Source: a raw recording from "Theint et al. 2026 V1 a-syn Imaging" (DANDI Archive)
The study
Thy1-jRGECO1a mice received alpha-synuclein pre-formed fibrils, which seed aggregates, or a control solution in primary visual cortex (V1). They were imaged awake through a cranial window over the following months, to ask how cortical alpha-synuclein pathology affects spontaneous and visually evoked neuronal activity.

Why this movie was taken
It is one of many sessions, this one with drifting gratings 6 months after injection; the file does not say which injection this mouse got. Two-photon imaging of upper-layer V1, head-fixed. Left: jRGECO1a fluorescence, brighter when neurons and their processes fire; it does not report aggregates. Right: same field, dF/F above each pixel's 30th percentile, black 0% to white +78%; faint flickering grain is photon noise. Pixels 1.1 µm. The clip is an excerpt, 0-59.6 s, 150 frames, 4 raw frames (10 Hz) averaged into each, 0.4 s apart, smoothed and rigidly aligned; motion in depth remains and bleaching is uncorrected. By protocol, gratings in one of 8 directions were shown to the opposite eye for 1 s, with 3 s gray between; onsets and directions are not in the file. The picture may be rotated or mirrored.

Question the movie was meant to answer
Do neurons in this field change their fluorescence during visual stimulation, and if so which, when and how strongly?

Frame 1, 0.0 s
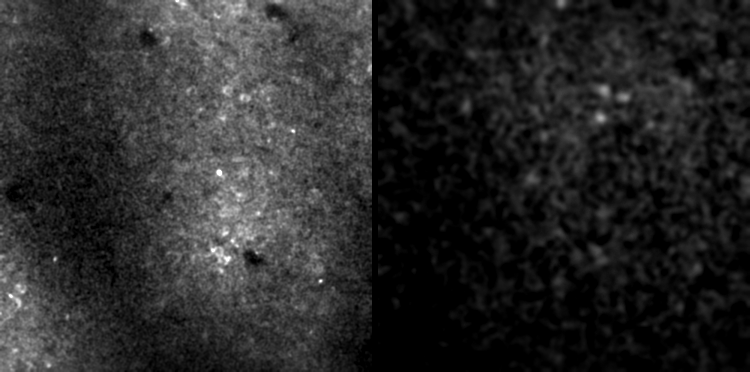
This is upper-layer mouse V1, where pyramidal neurons combine input relayed from the retina through the thalamus with local excitation, inhibition and behavioural state. In other mouse V1 recordings, many of these cells fire preferentially to certain grating directions. Spikes open voltage-gated calcium channels, and the calcium binds jRGECO1a and brightens it. In anaesthetised Thy1-jRGECO1a lines the signal halves within about 0.11-0.18 s of the last response peak (PMC6181368), so each 0.4 s frame mostly reports firing within it or just before. The gratings test which cells respond, and the wider study asks whether seeded alpha-synuclein alters that firing. This mouse's injection is unknown.

Small cell bodies sit within a diffuse haze of labelled dendrites and axons, while compact dark gaps are probably blood vessels in cross-section. The broad dim band is probably shadowed by a vessel nearer the surface. A few compact, intense spots show no matching dF/F rise; jRGECO1a accumulates in lysosomes in these lines (PMC6181368), so they are probably that, or autofluorescence, and cannot be read as aggregates.

The network is mostly quiet now. Three neighbouring spots, matching soma-sized bright profiles, are 40-50% above their own baselines, so these neurons have probably just fired. Whether a grating drove them or they fired spontaneously cannot be told from one frame without stimulus times.

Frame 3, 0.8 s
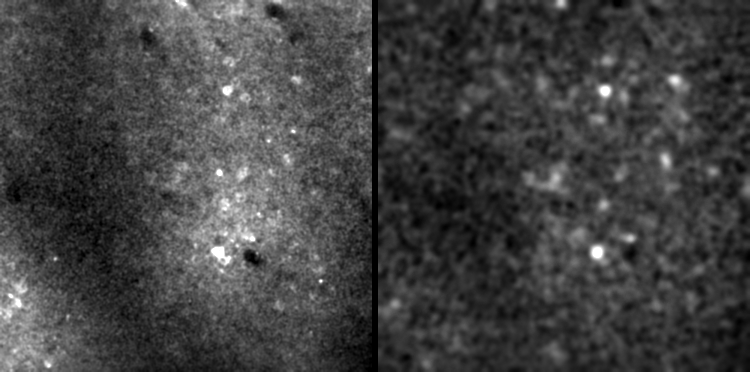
The network moves from near-quiet to a distributed burst. Two neurons climb over both frames to the top of the dF/F scale at 0.8 s: one of the three moderately active cells noted earlier, and one in the bright cluster beside the lower vessel. Calcium has probably entered both during bursts of spikes. At least three scattered cells, including one just above the vessel, reach about 60-70%, and others rise less. The first cell's two neighbours have faded by 0.8 s, so the trio does not fire as a unit.

The haze also lifts across the field, from about 4% to 16% above baseline, which would fit shared input exciting many dendrites and axons. Compact spots and vessel outlines keep their places and pattern, so a shift in depth is not needed to explain these rises. Ring-shaped profiles are expected when calcium brightens the indicator in cytoplasm around a dark nucleus.

A grating could recruit a sparse set like this, but so could arousal or spontaneous activity; one episode without onset times cannot decide.

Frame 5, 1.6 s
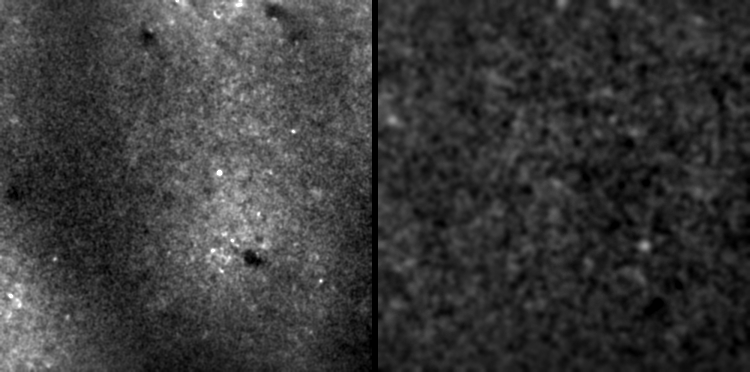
The somatic bursts end while the field's shared signal mostly persists. The cell beside the lower vessel drops from the top of the dF/F scale to a trace by 1.6 s, and the upper cell halves by 1.2 s and is weak by 1.6 s. No new group takes over. As spiking stops, calcium is pumped out of the cytoplasm and dissociates from jRGECO1a. Steps this steep fit the indicator, whose signal halved in about 0.11-0.18 s in other Thy1-jRGECO1a recordings (PMC6181368), so the falls need no movement to explain them.

The haze behaves differently: it slips from about 16% to 12% above baseline by 1.2 s and holds there at 1.6 s. Dendrites and axons are therefore probably still active after the strongest local somata have stopped, as ongoing input from elsewhere would produce. The upper soma's outline vanishes as its calcium falls, while compact spots and the vessel keep their pattern.

One small spot right of the vessel is raised by nearly half in this frame alone; brief firing is possible there but unconfirmed.

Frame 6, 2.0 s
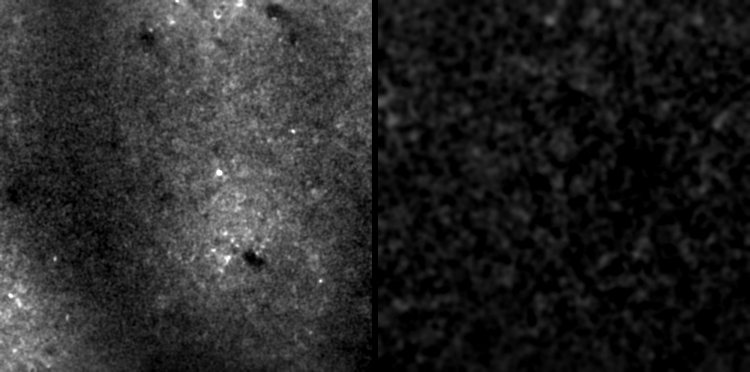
The network settles into quiet: no cell body stands out from its surroundings, and the haze of dendrites and axons, still about 12% above baseline at 1.6 s, sinks to about 4% across the whole field. The neuropil therefore reaches its floor later than the two strong cells, which had already lost most of their signal. Because the indicator itself clears within a few hundred milliseconds, this later fall probably marks the end of continuing synaptic and axonal activity rather than slow clearance alone.

The small spot right of the vessel is gone, so its rise lasted one frame at most. Beside the vessel, profiles in the cell cluster look clearer without a matching dF/F rise. Compact spots and vessel outlines are unchanged, so the simplest reading is that these resting cells stand out more against a dimmer haze. This lull could be a gray period, but without onset times that is a guess.

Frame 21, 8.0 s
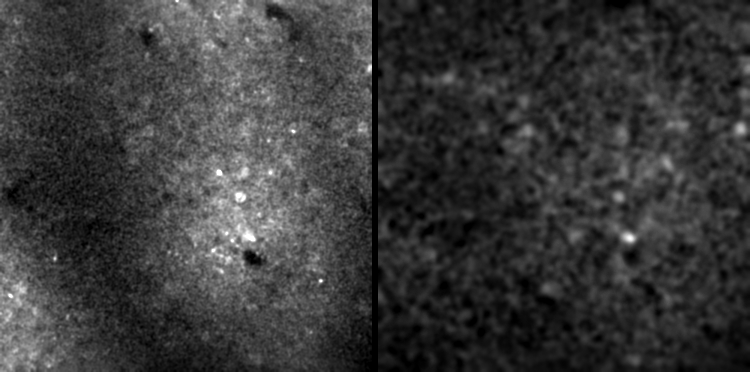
The network passes through two active episodes separated by near-silence, and different cells carry each one. The haze lifts by 2.4 s, when a neuron at the lower-right margin is near the top of the dF/F scale. Two cells in the cluster beside the lower vessel are raised by 3.2 s, one of them peaking near 70% at 3.6 s. A neighbour just above the vessel takes over at 4.0-4.4 s and a third cell at 4.8 s. By 6.0 s all are quiet, and the haze lies below its usual baseline.

The cell above the vessel is active again by 7.2 s and strongest at 8.0 s, as the third cell returns and the haze climbs to about 12%. Recurrence in identified cells makes repeated firing plausible, probably from shared input plus cell-specific drive. The third cell's ring brightens with its calcium while compact spots and vessels keep their pattern, so refocusing is not needed.

Field-wide rises near 0.8, 2.4-3.6 and 8.0 s are too few to test for the 4 s trial cycle.

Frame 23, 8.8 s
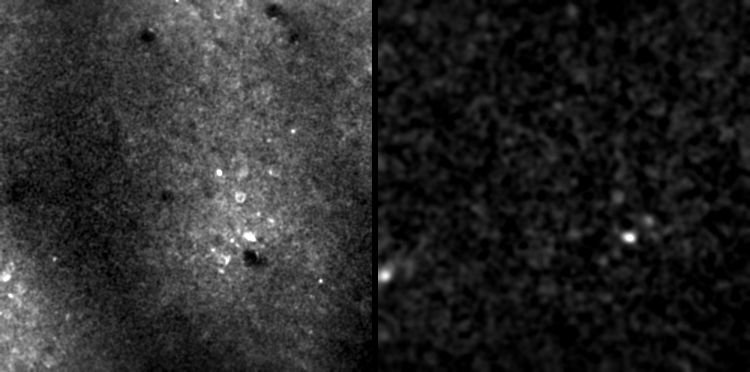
The network moves from a shared rise to sparse firing in a few neurons. The haze of dendrites and axons falls by about half within 0.4 s, while the cell above the lower vessel reaches the top of the dF/F scale and stays there at 8.8 s. Calcium entry there still keeps pace with clearance, so the cell is probably spiking after its surroundings quieten; saturation hides whether it is still rising.

A neighbour just beyond it appears at 8.4 s and is already weaker at 8.8 s, while a neuron at the far-left margin climbs across both frames to near the top of the scale. The third cell fades although its ring-shaped outline can still be made out, as expected for falling calcium. A cell at the opposite margin also fades. Such staggered timing suggests cell-specific drive, perhaps different tuning or local recurrent input.

The vessels and compact spots keep their pattern throughout, which makes movement an unlikely cause of these opposite trends. A grating response remains possible but untested without onset times.

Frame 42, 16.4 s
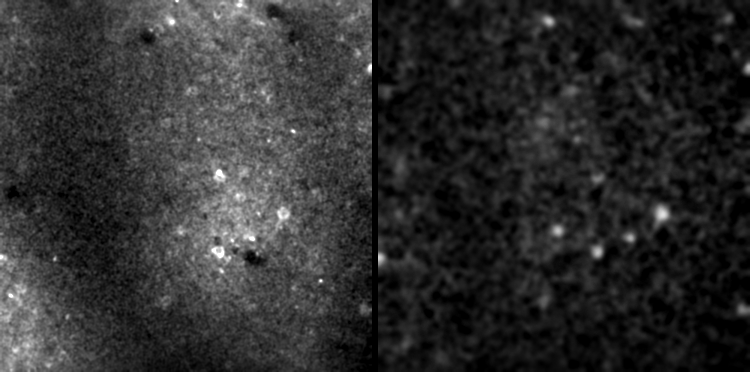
The network goes through several active episodes, each carried by a largely different set of neurons. The two strong cells of 8.8 s have quietened by 10.0 s. At 11.2 s a neuron beyond the lower vessel and one near the right margin are at the top of the scale. The first stays high until 12.4 s and is gone by 12.8 s, so it probably fired for more than a second and then cleared its calcium quickly. As the haze rises again, a cell near the upper vessel leads at 13.2 s and one right of the lower vessel at 13.6 s. Three cells at the top and right margins saturate at 14.4 s as the haze collapses.

From 14.8 to 15.6 s the haze falls well below its baseline, yet compact spots keep their contrast, which lost light would have reduced. This is probably a real drop in dendritic and axonal activity. One cell left of the vessel flashes to the top of the scale at 15.6 s within it.

By 16.4 s several cells around the lower vessel are moderately raised, including, weakly, the cell that led at 8.8 s. Such changing membership would fit different direction tuning, but also spontaneous activity.

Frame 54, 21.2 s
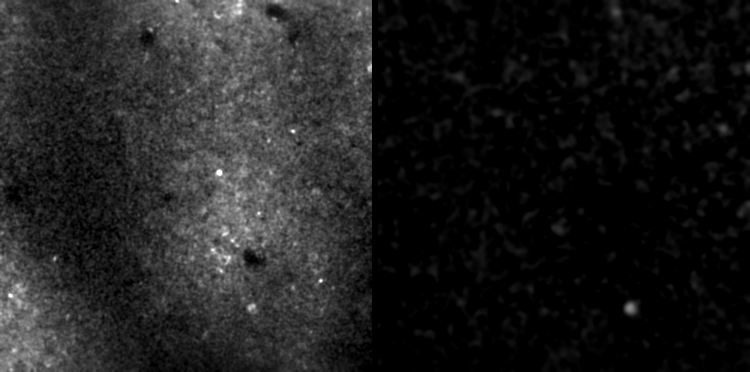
The network empties the 16.4 s episode by about 17.2 s, stays mostly quiet at 18.0 s, then fires again in a sparse set of neurons. At 18.4 s the cell below the lower vessel and one in the upper right saturate together, and a cell beside the cluster at the vessel is rising. That cell reaches the top of the scale at 18.8 s as the first two fall, and the ring-outlined cell that led at 16.4 s returns more weakly. By 19.6 s these have faded and a separate adjacent pair is raised instead, so activity moves between cells rather than building in one group.

The haze stays low at 18.4-18.8 s, which suggests selective drive more than broad input. Episodes only about 2 s apart cannot both follow onsets of a 4 s cycle at the same delay; off-responses, different response delays or spontaneous firing could contribute.

At 21.2 s one neuron below the vessel is raised, a different cell from its active neighbour at 18.4 s. The haze sinks below its usual baseline around it, while compact spots keep their contrast, so this lone rise is probably real firing.

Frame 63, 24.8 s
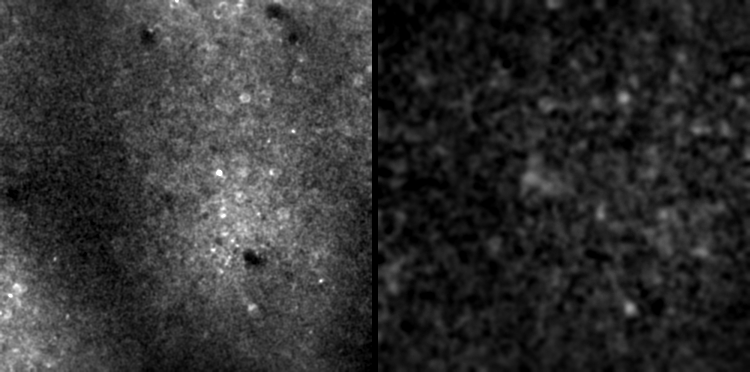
The network goes from near-silence to a broad, mostly weak rise, with individual neurons firing on the way. The cell below the vessel fades by 22.0 s. At 22.4-22.8 s the haze drops well below baseline while compact spots keep nearly all of their contrast. As at 15.2 s, dendrites and axons have therefore probably quietened, whether through lost input or inhibition; lost light would have dimmed the spots too. At 23.2 s a neuron near the lower-left corner is moderately raised over low haze. At 23.6 s the haze lifts and a different cell, beyond the vessel, leads.

The cell below the vessel returns at 24.0 s and stays raised at 24.8 s, so repeated firing there is plausible. A right-margin cell is raised at 24.4 s between these frames.

At 24.8 s the haze and scattered cells rise together, to about 8% in the haze, which would fit shared input or arousal. A patch wider than a soma could be neuropil or an out-of-focus cell. New rings appear where cells brighten, as cytoplasmic indicator would, and the fixed landmarks give no sign of a depth shift.

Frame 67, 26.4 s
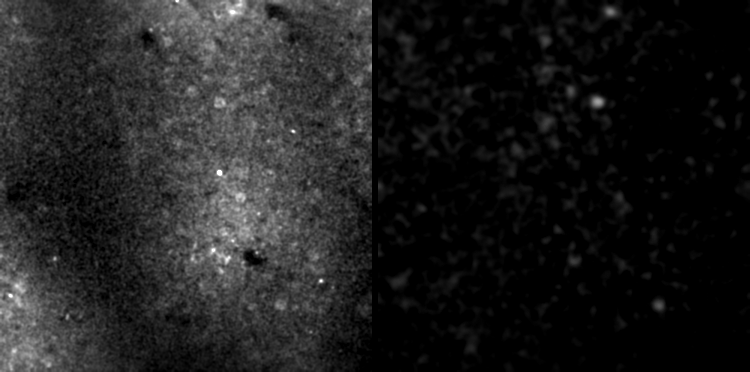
The network's shared rise peaks without leading cells, then breaks up and leaves a changing handful of neurons. At 25.2 s the ring-outlined cell in the upper field, already raised at 24.8 s, is slightly brighter, so it probably kept spiking. A soma-sized signal with a faint matching outline appears beside the wide patch; new firing or the same out-of-focus source could explain it.

At 25.6 s no soma stands out, yet the haze reaches its highest value of this episode, about 10% above baseline. Dendrites and axons can therefore be broadly active while local somata are mostly quiet, as they would be if much of the haze reflects incoming axons or subthreshold dendrites. A left-hand cell rises briefly at 26.0 s.

At 26.4 s a neighbour of the ring-outlined cell leads, with weaker cells near the top edge and below the vessel; the latter is not the cell active at 24.8 s. The haze falls by 4-8% in every part of the field, slightly more on the right, while compact spots and vessels keep their pattern. A shared drop in activity fits this better than tissue movement.

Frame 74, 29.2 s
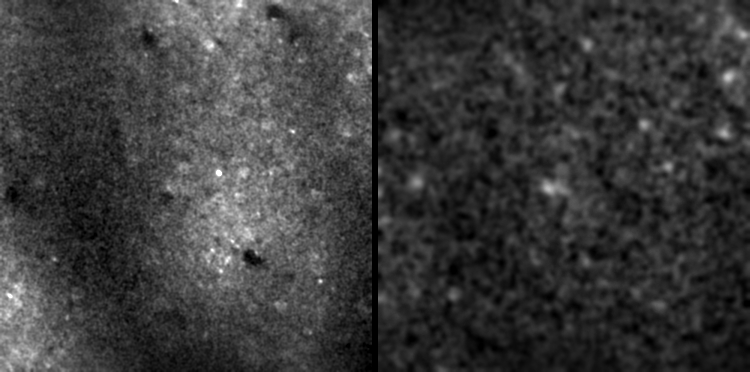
The network climbs out of a deep lull into scattered firing, then a broad rise. The neighbour of the ring-outlined cell fades by 26.8 s, and at 27.2 s the haze is far below its baseline while compact spots keep their contrast. As at 15.2 and 22.4 s, this is probably a real quietening of dendrites and axons, though the movie does not show whether inhibition or lost input causes it.

Cells in the cluster and above the lower vessel are moderately raised by 27.6 s, as the haze recovers. At 28.4 s distant neurons lead: one below the brightest compact spot, two near the lower-left margin, one of them close to the top of the scale, and one in the upper right. The first is gone by 28.8 s; loss within one frame is possible for an indicator that halves its signal in under 0.2 s in other Thy1 recordings (PMC6181368). The upper-right cell weakens, then recovers at 29.2 s, so repeated spiking is plausible there.

At 29.2 s the haze climbs to about 13% as right-margin cells join, fitting shared input or arousal.

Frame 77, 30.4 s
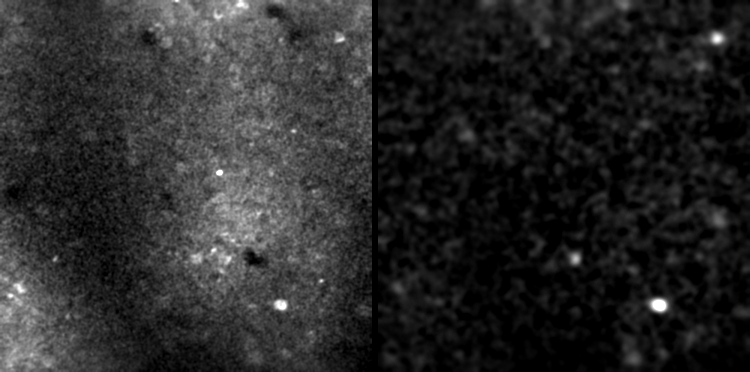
The network's broad rise peaks and then gives way to strong firing in a few neurons. At 29.6 s most somata raised at 29.2 s have faded, but the haze is at its highest, about 14% above baseline, so the shared signal outlasts those cells. A different upper-right neuron from the one raised at 29.2 s starts to climb and nears the top of the scale by 30.4 s. A cell below the lower vessel, quiet at 29.2 s, reaches the top of the scale by 30.0 s and holds it at 30.4 s.

Both stay bright as the haze collapses, so calcium entry probably keeps pace with clearance during repeated spiking. A field-wide change in collected light could not produce these opposite trends. Cells at the top and lower-right margins peak at 30.0 s and keep no more than a fifth of their signal at 30.4 s, which the indicator's fast decay allows. Fixed landmarks match their usual pattern slightly less well at 30.4 s, so a small movement may contribute there.

A cell left of the vessel joins at 30.4 s. Such staggered recruitment could reflect different tuning or spontaneous firing.

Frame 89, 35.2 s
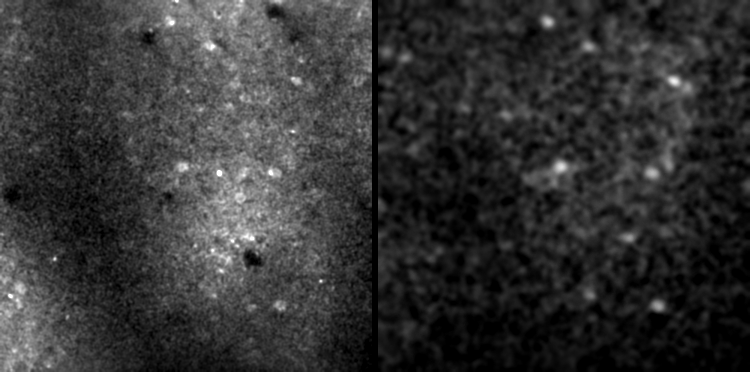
The network closes one active episode, falls quiet, then recruits a largely different set of neurons. The cell below the lower vessel stays at the top of the dF/F scale until 31.6 s, is moderate at 32.0 s and gone by 32.8 s. The indicator clears faster than this stepwise fall, so firing probably tapered off. A neuron near the upper vessel leads with it at 31.2 s, and a cell left of the lower vessel brightens at 31.6 s. The cell just above the vessel stays raised from 31.2 to 32.8 s as the field dims, supporting cell-specific firing.

By 33.6 s no soma stands out. At 34.4 s the haze is again far below baseline while compact spots keep their contrast, so dendrites and axons have probably quietened. The deepest lulls, near 15.2, 22.8, 27.2 and 34.4 s, lie 7.6, 4.4 and 7.2 s apart, close to multiples of the 4 s trial interval, which hints at visual pacing.

At 35.2 s the haze and scattered somata rise together, including cells flanking the brightest compact spot, and both vessel-side cells return. Different leaders in successive rises would fit gratings of different directions.

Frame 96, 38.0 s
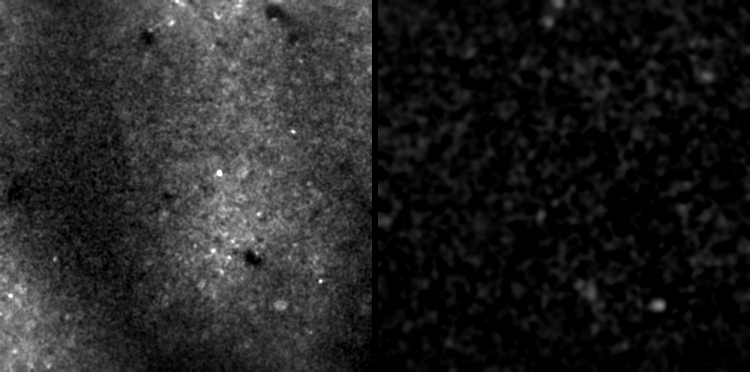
The network fires in two successive sets of neurons, then drops toward baseline. The cells flanking the brightest compact spot diverge: by 35.6 s the left one has faded, while the right one and its close neighbour surge to the top of the scale, as do an upper-right cell and a neuron near the top edge. At 36.0 s the right-hand pair has weakened, but the top-edge cell stays strong, so it probably kept spiking longer.

One upper-central neuron starts to rise at 36.4 s. By 36.8 s the haze has lifted most in the upper half of the field, and that cell, its neighbour and one left of the lower vessel saturate, with others near the upper edge close behind. At 37.2 s the first is still at the ceiling as another adjacent cell joins. Waves about 1.2 s apart could reflect onset and offset responses, or spontaneous firing.

At 37.6 s these cells have lost about two-thirds of their signal, a fall the indicator's fast decay allows, while the haze stays high. At 38.0 s the haze collapses and the below-vessel cell is moderately raised; fixed landmarks are unchanged, so renewed firing is likely.

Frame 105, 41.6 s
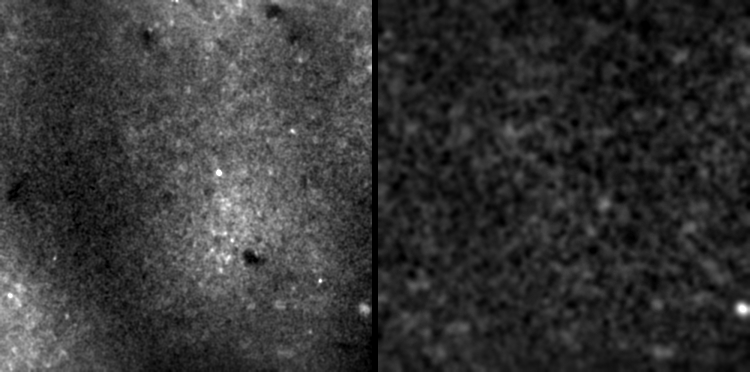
The network passes from a deep lull through sparse, changing firing to a broad rise. At 38.4-38.8 s the haze lies far below baseline while compact spots keep their contrast, so dendrites and axons are probably quiet. The lull follows the one near 34.4 s by about 4 s. Within it the below-vessel neuron surges, close to the top of the dF/F scale at 38.8 s and at it for 39.2-39.6 s, so its spiking is not simply part of the shared signal. A cell left of the brightest compact spot joins at 39.2 s.

The below-vessel neuron falls to moderate by 40.0 s, and by 40.4 s is weak as a cluster cell and distant neurons appear. Compact spots smear briefly between 40.0 and 40.8 s, so tissue movement may add to these changes and to the partial recovery at 40.8 s.

At 41.2 s the lower-right margin neuron climbs, and at 41.6 s it saturates as the haze reaches about 10%. The spots are sharp again by then, so the broad rise is probably activity; shared input or arousal would both fit.

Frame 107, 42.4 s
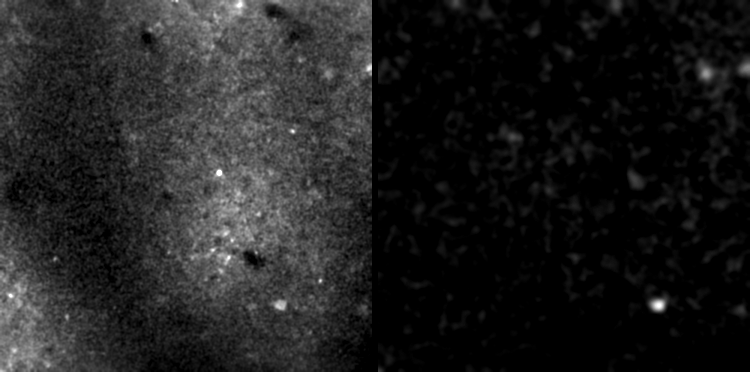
The network's broad rise breaks down, and strong firing passes from one neuron to another. The haze of dendrites and axons weakens at 42.0 s while the lower-right margin cell stays near the top of the scale. By 42.4 s that cell keeps only about a quarter of its signal, a drop the indicator's fast decay allows once spiking stops.

The below-vessel neuron, quiet by 42.0 s, reaches the top of the scale at 42.4 s, probably from a spike burst. Its outline reappears with its calcium, while the field dims by 5-8% in every quarter and fixed landmarks hold their pattern, so neither extra light nor refocusing is needed to explain the jump. Two upper-right cells also rise, one already faintly raised at 42.0 s.

The below-vessel cell's strong rises near 31, 35, 39 and 42.4 s come roughly 4 s apart, and several of them, including those at 38.8 and 42.4 s, come as the haze falls or is at its lowest. Repeated visual drive with a delay or off-response could explain this, as could spontaneous bursting or release from inhibition; onset times are needed.

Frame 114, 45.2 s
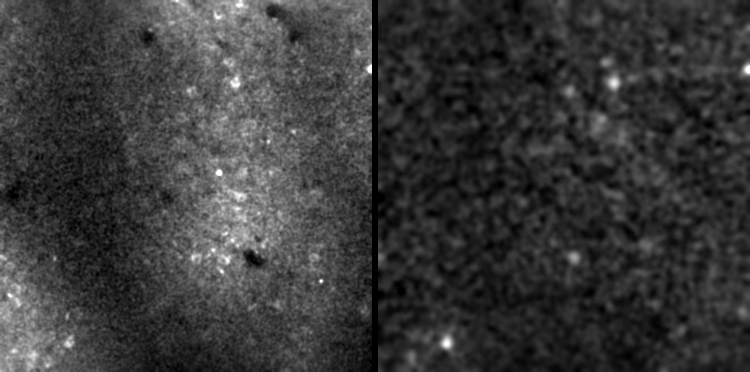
The network sustains firing in one neuron while others join briefly, then shifts into a broad rise led by different cells. The below-vessel neuron stays at the top of the dF/F scale from 42.4 to 44.0 s, is moderate at 44.4 s, faint at 44.8 s and gone by 45.2 s. The indicator clears faster than this, so firing probably tapered off. A cluster cell left of the vessel and one right of the brightest compact spot surge at 43.2 s, and a top-edge cell saturates at 43.6 s; all are weak or gone by 44.0 s.

The upper-right margin neuron strengthens and saturates by 44.4 s. At 44.8 s an upper-central cell joins as the haze lifts, followed by a lower-left neuron at 45.2 s. The below-vessel cell fades as the haze rises to about 12%, so collected light cannot explain the handover.

Haze rises near 29.2, 41.6 and 45.2 s and lulls near 34.4, 38.6 and 42.4 s both fall close to a 4 s spacing. That supports visual pacing of the neuropil, though single rises vary in timing and strength. New rings at 45.2 s fit cytoplasmic calcium in newly active cells.

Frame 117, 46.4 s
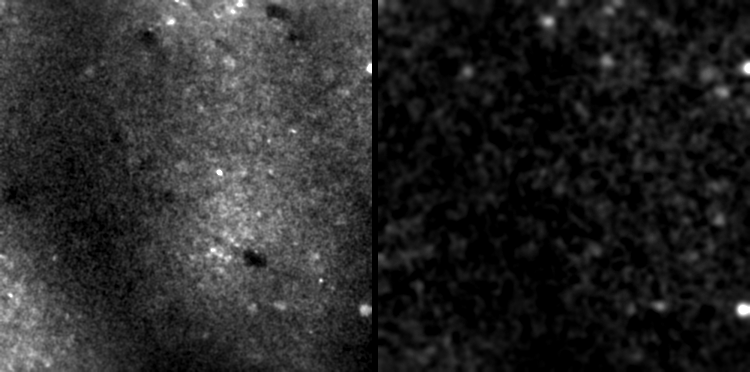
The network extends its broad rise for one more frame, then drops back to firing in a few neurons, mostly near the field's edge. At 45.6 s the haze of dendrites and axons reaches about 13%, but the upper-central cell has almost gone and the lower-left neuron is weakening, so their fall is not a general dimming. A ring-shaped cell left of the lower vessel, moderate at 45.2 s, strengthens as a neighbour just above the vessel appears. By 46.0 s both have largely given way to cells closer to the vessel's left side, and several right-hand neurons join.

A lower-right margin neuron climbs from 45.6 s and saturates, while the upper-right margin neuron has stayed saturated since 44.4 s. Both remain bright at 46.4 s as the haze collapses, so they probably kept spiking. Since the indicator decays within a few hundred milliseconds, 2 s at the ceiling points to prolonged firing, longer than one 1 s grating. Compact spots smear and rings blur between 45.6 and 46.4 s, so movement probably sharpens some single-frame rises here.

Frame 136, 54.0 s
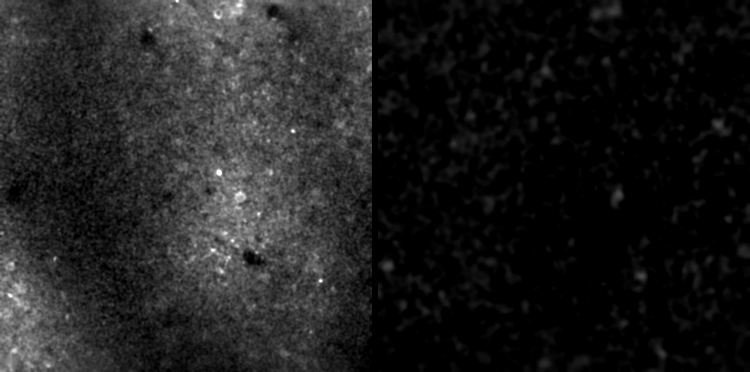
The network hands activity through several largely different sets of neurons, with one deep lull and a shallower one. By 47.6 s the two saturated margin cells have dropped away, and a lower-left neuron reaches the top of the dF/F scale as a few others rise more weakly. At 48.8 s cells left of the lower vessel and toward the right margin lead instead. The lower-right margin cell returns then and saturates at 49.6 s as the haze rises to about 9%. Having also peaked with the rises at 41.6 and 46.0 s, it probably fires repeatedly.

From 50.4 to 51.2 s the haze makes its deepest fall, while compact spots keep their contrast, so dendrites and axons are probably quiet rather than poorly lit. By 51.6 s the haze lifts, and clustered lower-left cells and a neighbour of the upper-right margin neuron are active. That neighbour fades and is raised again at 52.8 s, suggesting repeated firing, while the lower-left group has faded.

At 50.4 and 54.0 s resting ring-shaped somata stand out as the surrounding haze darkens, with fixed landmarks unmoved. This adds contrast, not firing, and needs no depth movement. The lull near 50.8 s follows that near 42.4 s by about two trial intervals.

